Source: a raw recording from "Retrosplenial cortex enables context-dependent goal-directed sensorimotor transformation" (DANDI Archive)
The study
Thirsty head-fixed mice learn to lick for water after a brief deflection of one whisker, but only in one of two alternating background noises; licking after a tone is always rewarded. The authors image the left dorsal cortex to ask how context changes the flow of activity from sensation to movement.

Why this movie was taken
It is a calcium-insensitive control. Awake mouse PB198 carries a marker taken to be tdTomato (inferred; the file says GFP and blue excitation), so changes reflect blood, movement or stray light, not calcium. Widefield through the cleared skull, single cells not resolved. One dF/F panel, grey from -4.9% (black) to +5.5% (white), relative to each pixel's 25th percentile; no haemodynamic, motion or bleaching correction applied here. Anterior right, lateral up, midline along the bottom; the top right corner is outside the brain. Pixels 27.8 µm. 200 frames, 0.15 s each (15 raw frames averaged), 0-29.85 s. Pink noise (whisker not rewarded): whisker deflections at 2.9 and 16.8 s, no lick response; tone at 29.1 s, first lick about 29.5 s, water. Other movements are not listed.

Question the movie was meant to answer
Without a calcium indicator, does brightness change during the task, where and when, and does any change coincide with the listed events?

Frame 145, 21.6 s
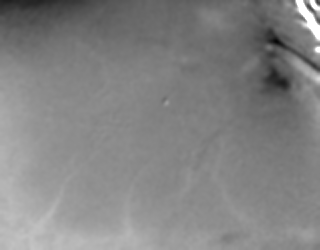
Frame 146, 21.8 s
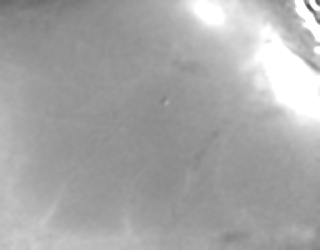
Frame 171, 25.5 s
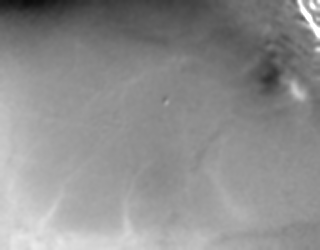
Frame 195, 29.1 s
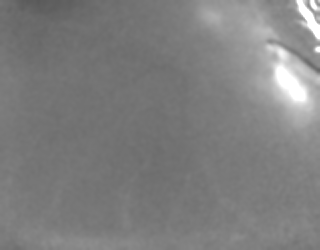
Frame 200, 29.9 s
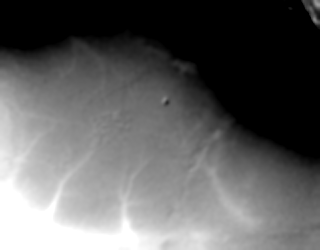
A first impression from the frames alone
Veins lose their pallor before the tone while a separate displacement marker does not return. Seen: the edge line is pale at rest in the first half (5.1, 7.7-8.1, 9.3, 11.8-12.2 s). It is dark at 28.1, 28.9 and 29.1 s, although the bright edge spot has returned to nearly its earlier resting shape. Over 28.1-29.1 s the veins go from clearly pale to faint while the line stays dark. Earlier (about 26.9-28.2 s) the veins kept their contrast while the surrounding cortex dimmed. Inference: the preparation has a lasting small offset after the large movements, and simple re-registration to the old position cannot explain the fading veins. A slow change in venous blood is therefore a somewhat better candidate here than elsewhere, although focus or light drift remains possible. Established knowledge: oxyhaemoglobin absorbs more than deoxyhaemoglobin over much of the usual blue excitation band, so more oxygenated blood would not simply make veins paler. The notes' oxygenation alternative needs its sign checked against the real filters.

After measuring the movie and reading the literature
Brain-surface veins fade after movement, unlike displacement
In one mouse whose brain glow does not report nerve activity, surface veins that had turned pale after large image disturbances faded over about two seconds while a marker of tissue shift stayed put, so a sideways slip of the picture cannot explain the fading; a change in blood is likely but untested.

What cannot be tested comes first: there is no second wavelength, raw baseline, focus measure or face video, so blood is the best guess, not a demonstrated cause.

What is seen is solid. In the last seconds before the tone, 4 of 4 traced veins running to the midline fade (for example 0.48 to 0.19%), about ten times frame noise in the mean of three. The thin edge line, pale earlier, is dark and stays so (-1.06 +/- 0.05), and left-right asymmetry across the veins is flat. So sideways slip cannot be the main cause of this one fade. The stationary marker does not measure focus.

Averaging 15 frames and 0.8 px smoothing could blur fast movement, but sharp blur of a dark line would leave negative flanks that 3 of 3 fade profiles lack. Simulation shows wide blur or haze, above about 8 px, would not. Subtracting each pixel's 25th percentile shifts the zero but cannot make a change over time. The excerpt was not chosen for the event, yet holds only one such fade.

Evidence for blood: whole vessel trees change, contrast held while cortex dimmed, and in another movie of the same mouse one vessel darkened while the draining veins paled. Evidence against: the fade follows cortex brightness closely (r 0.95); 6 of 9 edge-darkening events left no lasting pallor, only the 2 long ones clearly did; no consistent lag exists; and asynchrony between veins proved weak.

Repeat: the fade itself recurs in 1 of 5 other movies, same mouse, 3 of 3 veins. The separation from an unmoved marker recurs in 0 of 5: there the line lost half its depth. Two other mice show vein drops that go with dimming cortex. I claim no more than this mouse.

I put venous blood at about 62%. Volume or oxygenation is open, and the first reader's caution about sign depends on the filter: the paper's tdTomato setting is 563 nm excitation, the file says 488 nm and GFP.

The passages of the source paper that I read do not report it; its control supplement appears to show trial-aligned images. The nearest paper opened, PMC11931294, already shows early haemoglobin loss in draining veins with locomotion, and PMC12119086 shows blood-driven brightness in GFP controls. What remains new is small: one recovery separated from lateral offset. Its use is a caution for uncorrected medial pixels crossed by veins.

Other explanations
Wide blur, surface haze or slow axial focus: 18%. For: wide blur fits the profile; tissue kept an offset; movement frames change veins and asymmetry together. Against: opposite-sign vessel in one other movie, flat dot contrast. || Added stray light or scaling with tissue brightness: 16%. For: r 0.95 in the fade; drops in PB195 and PB197 go with dimming cortex. Against: a cortex-plus-spot fit from 0-18 s (R2 only 0.56, small signal range) leaves 0.21-0.38 unexplained, and contrast held as cortex fell. || Lateral displacement as main cause: 2%, against flat line and asymmetry. || Noise, splice, bleaching, saturation: 1%. || Anticipation of the tone: 1%; 1 tone in this movie, and the repeat had no tone.

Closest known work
Nearest: PMC11931294 (opened): draining veins beside the sagittal sinus lose total haemoglobin early at locomotion onset, with apparent constriction. Same: vessel class and direction if paler means less blood. Differs: multi-wavelength reflectance, measured locomotion, 2343 events; here fluorescence, inferred movement, and the recovery phase. New here: only that one recovery was separated from a lateral-offset marker in a fluorescence control. || PMC12119086 (opened): behaviour changes GFP control brightness through blood, including widefield; regional and cell averages, not draining veins. || PMC4181491 (abstract opened): dural vessels mostly constrict on running, pial veins dilate slowly, which would darken pial veins and so speaks against a simple pial reading. || PMC9010417 (search result only): locomotion affects haemodynamic responses.

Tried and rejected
Lag and low-pass models: lag sign not consistent. Asynchronous veins: recounted, weak, withdrawn. Edge line in rec_16214361 first missed, then remeasured as partly recovering. Fade width against displacement-derived vein width: narrower in A and B, wider in C, so constriction and oxygenation cannot be told apart. Blur simulation: excludes narrow, not wide blur. PB197: one of two traces failed.

